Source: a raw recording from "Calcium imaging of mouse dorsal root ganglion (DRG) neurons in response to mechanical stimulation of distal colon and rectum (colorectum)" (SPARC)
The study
The authors image dorsal root ganglia (DRG) ex vivo, still connected to the colorectum, while the colorectum is distended, sheared by fluid flow or exposed to chemicals, to characterise its sensory neurons and map where they lie.

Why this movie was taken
It is one of many recordings across ganglia, animals and stimuli. This is the L5 DRG of a male mouse (25.8 weeks, saline group); the file name indicates mucosal shear. VGLUT2 sensory neurons express GCaMP6f (brighter when calcium rises); widefield. Only a small share of a ganglion's neurons serve the colon. Top panel: fluorescence as deposited, reduced in size. Bottom panel: same field, aligned, each spot's rise over its baseline relative to its surroundings (black none, white 4%), lightly smoothed; it hides field-wide changes, and focus shifts, movement or debris can light it up. Rings or crescents there when tissue shifts are probably dust. 175 frames, 0 to 34.8 s, one kept in 12, so brief events can be missed. Stimulus onset and scale are not recorded; the record's pixel size and frame rate don't fit this file. It was not chosen for its content and may be uneventful.

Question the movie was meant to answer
Does the fluorescence of any cells in this ganglion change during the recording, and if so, where, when and for how long?

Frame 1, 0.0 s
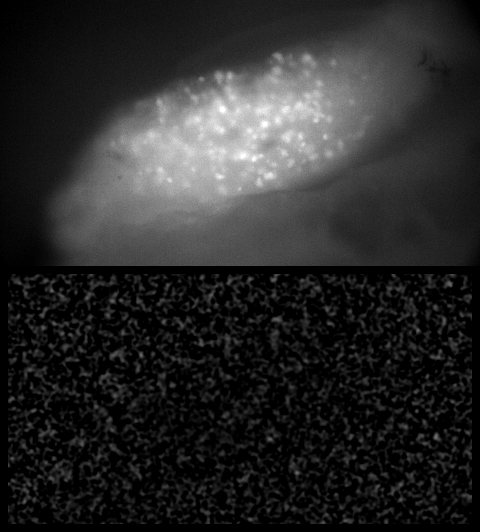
The L5 dorsal root ganglion holds the cell bodies of sensory neurons, each sending one axon branch out to skin, muscle or viscera and the other into the spinal cord. The VGLUT2 neurons, which release glutamate, carry GCaMP6f, and their somata appear as dozens of bright round spots packed in the swollen middle of the ganglion, while the paler tapering ends are probably mostly axon bundles of root and nerve. When shear deforms the colonic mucosa, mechanically gated channels in afferent endings can depolarise them; spikes travel to the ganglion, invade the soma and open voltage-gated calcium channels. GCaMP6f then brightens within tens to hundreds of milliseconds of a spike and fades over roughly a second or less after a short burst, longer if firing continues. In mice, colonic afferents arise mainly from the thoracolumbar and lumbosacral ganglia, with L5 usually a minor contributor, so few or no responders would be unsurprising.

At this moment the neurons look at rest: the change map holds only fine grain spread alike over ganglion and surroundings, with no soma-sized rise. The bright somata therefore need not be firing; their steady glow reflects indicator level, resting calcium and depth, with out-of-focus cells adding haze.

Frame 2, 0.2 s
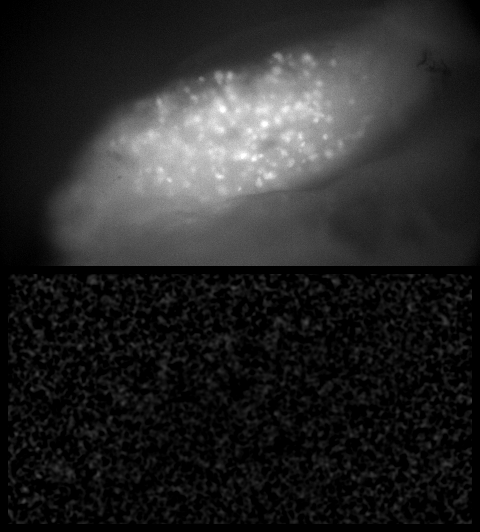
The ganglion's neurons stay quiet across this fifth of a second: no soma brightens above its neighbours, and the same cell bodies keep the same relative glow. The change map still shows only fine grain, as strong over the surrounding tissue as over the neurons. The grain is fainter than before, but it weakens everywhere at once, which points to camera or averaging noise rather than to neurons falling silent together.

GCaMP6f would normally have had time to begin brightening after a burst of spikes in this interval, so a strong response starting at the outset is unlikely in the neurons that are in focus. One or two spikes in a deep cell could still be lost in the out-of-focus haze. Whether shear has begun at the mucosa is unknown, so this silence may simply be the resting baseline rather than a failure to respond.

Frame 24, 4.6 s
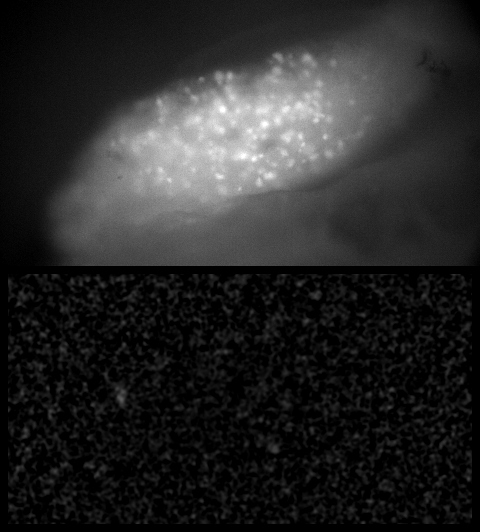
One neuron, or a tight pair, has probably begun to fire while the rest of the ganglion stays quiet. A soma-sized patch at one end of the neuron-rich zone, near its edge, has risen above baseline by about 1%. It was absent at 0.2 s, present by 1.0 s, and has held the same place since with little change in strength.

GCaMP6f fades within about a second of a short burst, so a rise lasting over 3.5 s suggests repeated spiking that keeps calcium entering the soma, rather than one volley. The small size may reflect slow firing, or a deep cell diluted by haze, since no soma there stands out as brighter in the fluorescence itself. A slight local focus shift remains possible, though neighbouring somata show no matching change.

A second, fainter patch among the bright cells near the opposite margin appears only now, so it is not yet an event. Without the stimulus time, shear-evoked and spontaneous firing cannot be separated.

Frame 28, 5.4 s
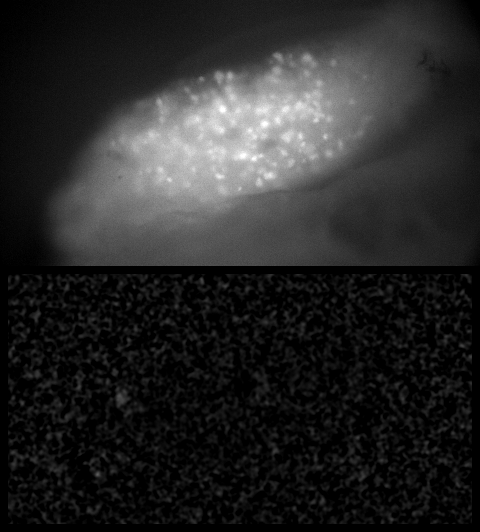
The same neuron, or tight pair, at the end of the neuron-rich zone keeps its calcium raised, with a rise of still about 1% on the map that has now lasted over four seconds and has sagged only slightly from its best level near 2 s. Well-separated spikes should give GCaMP6f a sawtooth of jumps and decays, and in DRG somata it resolves them up to about 4 Hz (PMC6513768). A level this flat therefore fits steady firing fast enough for the rises to merge, a deep cell whose jumps are diluted by haze, or slow calcium entry without spikes. It also fits a small lasting focus or tissue shift, so firing remains only probable.

The fainter, compact patch near the opposite margin jumps up within about 0.2 s, peaks at 4.6 to 4.8 s and is fading but still just above the grain at 5.4 s. A fast rise with a slower fall is what one or two spikes would leave, and it is stronger than ordinary grain. It lies beside the tissue edge with no soma visible there, however, so slight movement is as likely as a cell.

A new speck in the pale tapering end appears only in the current frame, so it does not yet count as activity. The remaining neurons stay quiet.

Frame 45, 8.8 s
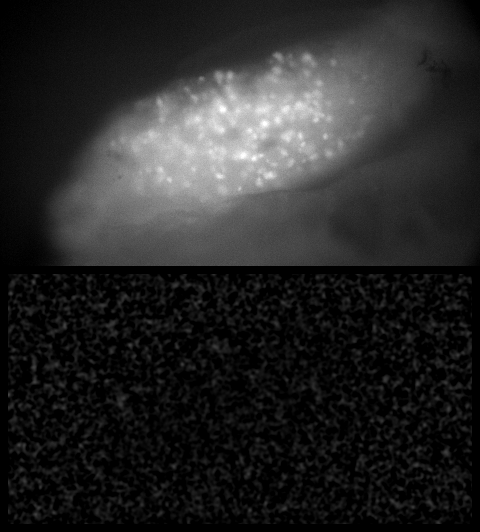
The one probable responder is quietening, but very gradually. Its calcium signal was strongest near 2 s, wavers around three quarters of that level from about 6 to 8.6 s and dips to about half by 8.8 s, so the rise has lasted over eight seconds. A sag this slow is far longer than GCaMP6f's fade after a short burst. Firing that thins out gradually, as in an adapting afferent, would do this, and so would slow calcium clearance by membrane pumps, the endoplasmic reticulum and mitochondria after prolonged entry. The fall argues against a permanent tissue shift, but the slower the change, the more a gradual focus drift can mimic it.

The speck in the pale tapering end persists weakly at 6.0 s and is lost by 6.6 s, too faint to call activity. A faint patch near cells at the upper margin appears only now, no stronger than a streak outside the ganglion. No other neuron shows a sustained rise.

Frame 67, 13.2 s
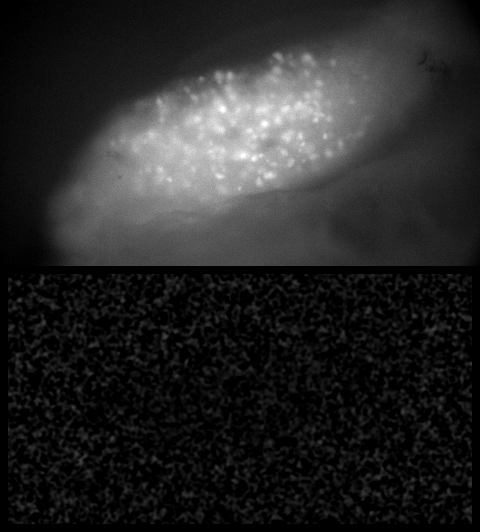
The one probable responder returns to rest. Its patch keeps weakening past 9.6 s, sinks into the grain between about 11 and 12 s and reaches its floor near 13 s. The episode therefore lasted about eleven seconds, with an onset under a second and a decline drawn out over roughly ten.

That asymmetry fits a neuron that started firing abruptly and then slowed, with pumps and mitochondria clearing the remaining calcium. An afferent adapting to a maintained stimulus, a stimulus that ended and a spontaneous bout of firing would all look alike here. The fluorescence there did rise, by about 2% against its surroundings at best, but over a broad, blurred area rather than a distinct soma, so a deep cell is the likeliest source and a slowly reversing focus shift is not excluded.

The patch at the upper margin is gone by 9.6 s, so it was probably noise. A compact speck in the paler tapering end, near the upper margin, is just emerging from the grain by 13.2 s, too recent to call another neuron's response.

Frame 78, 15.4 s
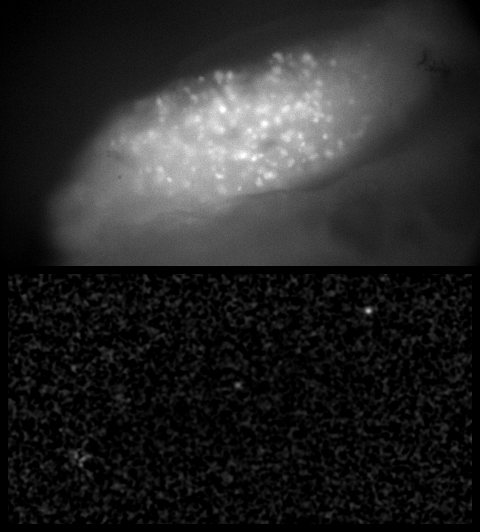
A different neuron has probably begun to fire, out in the paler tapering end near the ganglion's upper margin, beyond the main cluster of somata. Its compact, soma-sized patch emerges from the grain at about 13 s, is clear by 14.4 s and is strongest now at roughly 3%, always in the same place. One volley would jump and then fade, so a climb over more than two seconds suggests repeated spikes adding calcium faster than the cell clears it. The fixed position argues against drifting debris, and the fluorescence at that point rises about 5% against its surroundings, but no soma is visible there at rest, so a weakly labelled cell is a guess.

A second, weaker patch among the central somata emerges at about 14.4 s and has grown since, too recent to call firing. Irregular streaks in the opposite tapering end flicker and then strengthen; they lack a soma's shape, so moving tissue or dust is likelier, and some movement may be under way. Whether these changes reflect mucosal shear remains unknown.

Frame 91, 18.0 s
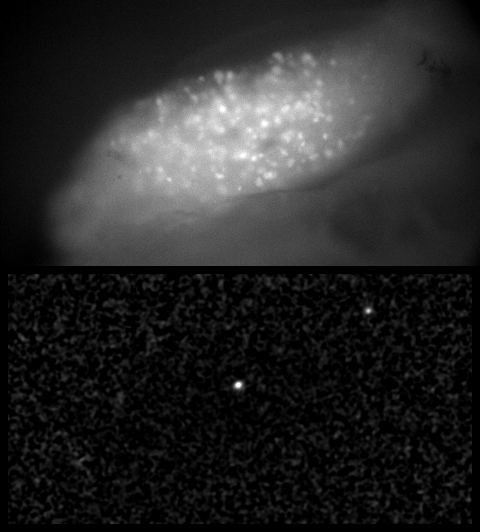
A neuron among the central somata is now firing, the most convincing response so far. The weak patch seen there at 15.4 s strengthens at 15.8 s, reaches the 4% display ceiling by about 16.4 s and stays there through 18.0 s, while the fluorescence at that soma settles about 6% above its earlier level. GCaMP6f rising for more than two seconds and then holding suggests a train of spikes whose calcium accumulates until entry and clearance roughly balance. Nearby somata stay flat, so tissue movement is a poor explanation, even though the streaks in the opposite tapering end persist.

The neuron near the upper margin weakens to about two thirds of its strength at 16.4 to 16.6 s, then recovers fully by 17.4 s and slightly exceeds its first peak. A fall with a rapid rebound needs fresh calcium entry, so a pause in firing followed by renewed spikes fits best. The two cells began within about two seconds of each other, which hints at a shared drive such as shear but could be coincidence.

A weak, blurred signal has also returned since about 15 s at the place of the first probable responder, at roughly half its earlier strength. It may be firing again, but it returns while the streaks show movement, so it stays doubtful.

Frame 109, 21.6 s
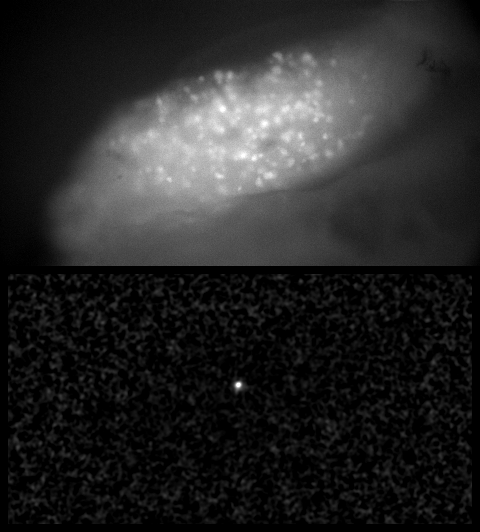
The two active neurons now part ways. The neuron near the upper margin quietens: its calcium holds to about 19.2 s, falls to under half by 21.0 s and at 21.6 s has sunk into the grain, although its averaged fluorescence is still between a quarter and a third of the way up from rest. The episode has lasted over eight seconds. The two-second decline suggests spikes thinning out rather than stopping at once, though slow clearance could add to it.

The central neuron stays at the display ceiling throughout, now about seven seconds after it began, and its fluorescence is steady at a little over 6%. Continued firing is the simplest explanation. In DRG neurons generally, mitochondria that take up a large calcium load can add a shoulder or plateau to the recovery (PMC3481352), but that appears as calcium falls, and this cell has not fallen. If both cells share a drive, they differ in adaptation or calcium handling; independent firing fits equally well.

The weak signal at the first responder's place lingers to about 21 s and then fades, while the streaks in the opposite tapering end flicker until about 20.4 s. At the lower margin, a compact spot brightens for less than a second around 21.2 s where a similar one appeared near 4.8 s; a few spikes or movement of the tissue edge could do this.

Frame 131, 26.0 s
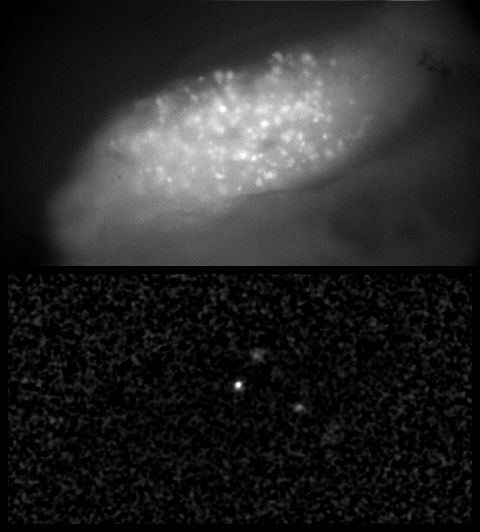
A third neuron, probably a deep one, now joins the central neuron. Between the central somata and the upper margin, a diffuse patch rises from about 23.0 s, is clear by 24.0 s and is still there at 26.0 s at roughly 1%. It is about twice as wide as the central cell's patch, which fits a soma below the focal plane, with calcium held up by repeated spikes. A smaller, sharper patch among the somata toward the opposite margin emerges at about 25.0 s and grows steadily to 26.0 s, so another neuron has probably begun to respond.

The central neuron stays at the display ceiling, almost twelve seconds after it began. Its fluorescence holds near 6% with at most a slight sag, so the plateau is real rather than a product of the clipped display; sustained firing explains it best.

The compact spot at the lower margin brightens again at 22.0 to 22.8 s and is lost by 23.2 s. A partly ring-shaped patch nearby builds from about 21 s and lasts to 26 s; that shape suggests dust displaced by slight tissue movement, which also weakens the case for the brief spot being a cell. Activity is spreading to few cells at staggered times, which does not establish a common shear drive.

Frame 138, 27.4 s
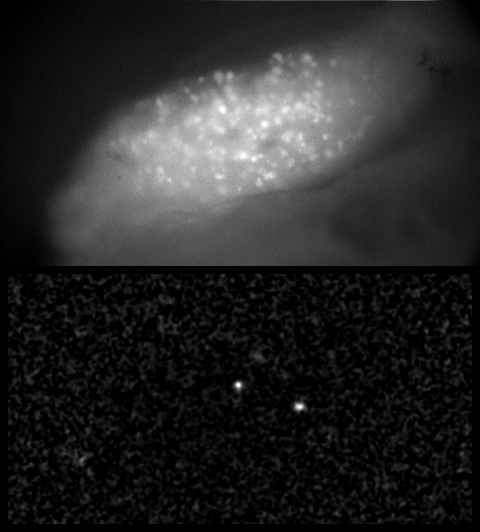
A fourth neuron, among the somata toward the lower margin, is now firing strongly. The sharp patch already growing there by 26.0 s climbs without pause and levels off at the display ceiling by about 27.0 s, with the fluorescence at that soma about 6% above its earlier level. A climb lasting roughly two seconds from its first trace suggests a train of spikes adding calcium faster than the soma clears it, as in the central neuron at its onset. The compact, fixed patch and the flat signal in neighbouring somata argue against movement.

The deep neuron stays active beside it: its blurred patch on the map dips slightly by 27.4 s, but its fluorescence holds at nearly 2% above rest, so its firing has probably not slowed much. The central neuron stays high, perhaps slightly weaker, so the three cells are not rising and falling together; different afferent thresholds and adaptation, or independent firing, would explain this.

The partial ring at the lower margin is lost by 26.8 s. Streaks flash back in the opposite tapering end at 27.4 s as the tissue makes a small, real shift, so slight changes in any cell at this moment need caution.

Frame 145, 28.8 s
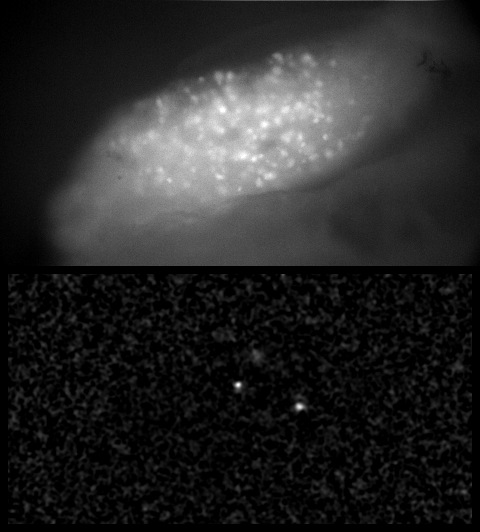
The central neuron and the one toward the lower margin both keep their calcium high, now about fourteen and nearly four seconds after they began. The newer cell has stopped climbing and perhaps dimmed slightly by 28.8 s. It has not decayed as it would after a single short burst, so calcium entry probably roughly balances clearance, most simply through continued spiking. The central cell sags by about a tenth of its response through the same interval; slightly slower firing would do this, but the sag coincides with the small tissue shift, so a focus change is as likely.

The deep neuron also remains active, with its fluorescence about 2% above rest and its diffuse patch a little clearer from 28.4 to 28.8 s. Slow, irregular or deeply blurred firing would hold such a level, and the ripple is too small to separate renewed firing from noise.

The streaks in the opposite tapering end disappear by 27.8 s, so they were probably a local tissue shift. A faint diffuse patch between the deep neuron and the upper margin is clear only at 28.8 s, too recent to count as another cell joining.

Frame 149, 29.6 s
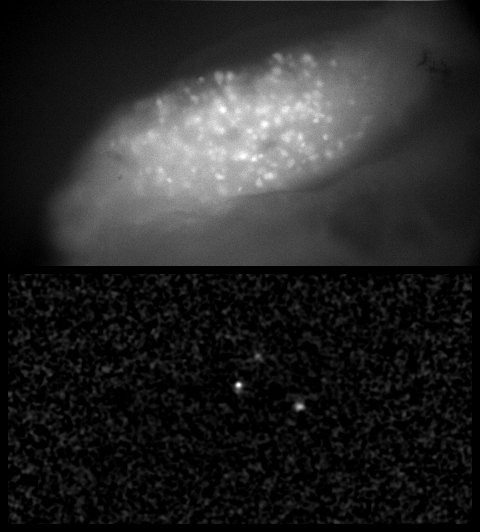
The two strong responders are separating slightly: the central neuron holds its calcium at the display ceiling, now about fifteen seconds after onset, and is recovering from its small sag, while the one toward the lower margin dims modestly by 29.6 s but stays well above baseline. A slow decline only two to three seconds after its climb fits a neuron whose firing is thinning out, as in an adapting afferent. If spiking had stopped, GCaMP6f would usually have fallen further by now, unless the calcium load is slow to clear. Its neighbours stay flat, so a focus change is unlikely.

The deep neuron keeps its calcium raised: its patch weakens at 29.2 and 29.4 s and looks smaller and more compact at 29.6 s, but its fluorescence is still close to 2% above rest. Such flicker could be a few extra spikes or noise, and one frame cannot separate these.

The faint patch nearer the upper margin is lost by 29.0 s, so it was probably noise rather than another recruited cell.

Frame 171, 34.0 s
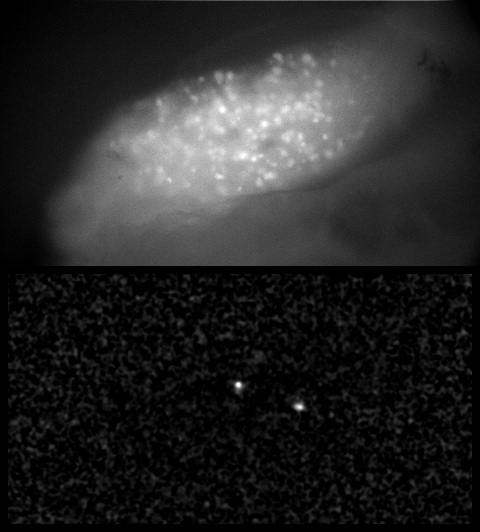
The neuron toward the lower margin has probably resumed or quickened its firing. Its calcium keeps dimming to a low at about 30.0 to 30.4 s, roughly 70% of its earlier rise, recovers most of the way by 31.0 s, wavers near 31.8 s and is strong again from 32.2 to 34.0 s, nine seconds after it began. Slow clearance can only prolong a decline, so this second rise needs fresh calcium entry, most simply another train of spikes. Simple adaptation therefore no longer fits; waxing and waning discharge fits better.

The central neuron stays at the display ceiling, now almost twenty seconds after onset. Its fluorescence is rising while the lower cell is at its low, and the lower cell's neighbours stay flat, which argues against a common focus shift and for separate firing patterns.

The deep neuron is weaker but still active: its diffuse patch is faint on the map, with small ups and downs, yet its fluorescence remains about 1.5% above rest at 34.0 s, so its firing has probably slowed rather than stopped. A faint patch on the far side of the central neuron is visible for under a second around 31.8 s, so no new cell is recruited.

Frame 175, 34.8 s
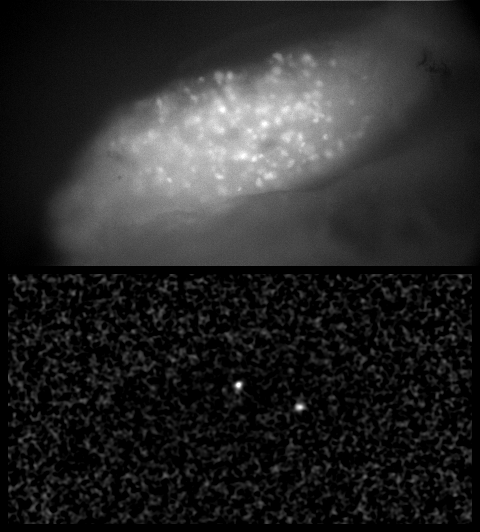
The central neuron and the one toward the lower margin both still hold raised calcium when the recording ends, just over twenty and about ten seconds after they began. Neither changes clearly from 34.0 to 34.8 s, so entry still roughly balances clearance, most simply through continued firing. The deep neuron is fading: its patch is lost on the map by 34.8 s, where grain strengthens across the whole field as at the start, but its fluorescence was still about 1% above rest just before, so its episode is probably cut off too.

Counting the doubtful first responder, about five neurons changed among dozens, at staggered times and for roughly eight to twenty seconds each. Few responders are what L5 should give, yet in an earlier study of this kind of preparation only seven of 791 colonic afferents lay in L5, and all seven were high-threshold distension cells rather than shear-sensitive ones (PMC6513768). Some of these neurons may therefore serve other tissues or fire spontaneously. Their separate onsets and the lower cell's solitary dip suggest different thresholds and adaptation, or independent firing; without the stimulus time, shear cannot be named as the cause.

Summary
DRG neurons carry signals from peripheral endings to the spinal cord. Spikes invading the soma open calcium channels, and GCaMP6f brightens. Dozens of labelled somata glow here, but most show no detectable change, so their steady glow need not mean firing. A weak, blurred signal at one end of the neuron-rich zone rose by 1.0 s, sagged slowly until about 12 s and returned at half strength from about 15 to 21 s; a focus shift is not excluded. A neuron in the tapering end, near the upper margin, was active from about 13 to 21.6 s, with a brief dip at 16.5 s. A central neuron rose from about 14.4 s and stayed high to the end. A diffuse, probably deep cell rose from about 23 s, held about 2% above rest to 30 s, then slowly weakened without fully returning to rest. A neuron toward the lower margin rose from about 25 s, dipped near 30 s, recovered by 32.6 s and remained high at 34.8 s. Repeated spiking best explains these long rises, but spikes were not recorded directly.

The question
Yes. Three neurons give convincing rises, each of 5 to 7% against their surroundings: the upper-margin cell (about 13–21.6 s, with a fading tail), the central cell (14.4 s to the end) and the lower-margin cell (about 25 s to the end). The deep cell (about 23 s to the end, fading) is weaker but clear. The first responder (about 1–12 and 15–21 s) is doubtful, and a compact spot at the lower margin, seen for about a second near 5 s and twice between 21 and 23 s, may be movement. Brief or deep events could be missed, and three endings are cut off. The four clearer cells stay flat in a distension recording of the same field in which another cell is active, which would suit shear-only afferents. They are equally flat in a second shear recording of this ganglion, perhaps focused at another depth. The movie therefore cannot show that shear, or the colon, drove any cell.

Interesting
1. The central neuron kept its calcium high for just over 20 s with no more than a slight sag. In DRG neurons, mitochondria can add a plateau while calcium is falling (PMC3481352), but this cell never fell first, so slowly adapting firing is likelier. The plateau is near certain, its cause less so. Recording spikes from its axon during imaging, then blocking mitochondrial calcium exchange, would separate them.

2. Two neurons dimmed and rebounded while others held: the upper-margin cell at 16.5 s and the lower-margin cell at 30 s, when its neighbours were flat. Waxing and waning discharge is likely, perhaps from fluctuating drive at the ending or from intrinsic excitability. I am fairly sure of the dips, unsure of their source. Repeated timed stimuli, then silencing the nerve between colon and ganglion, would test whether the rhythm arrives from the periphery.

3. The upper-margin neuron lies in the tapering end, outside the main cluster, with no soma visible at rest. It may be a dim, outlying sensory neuron, and resting brightness may be a poor guide to activity. I am moderately confident. Focusing through depth would confirm a soma, and retrograde tracer from the colon would show whether it is a colonic afferent, which matters because earlier work found very few in L5 and none sensitive to shear (PMC6513768).

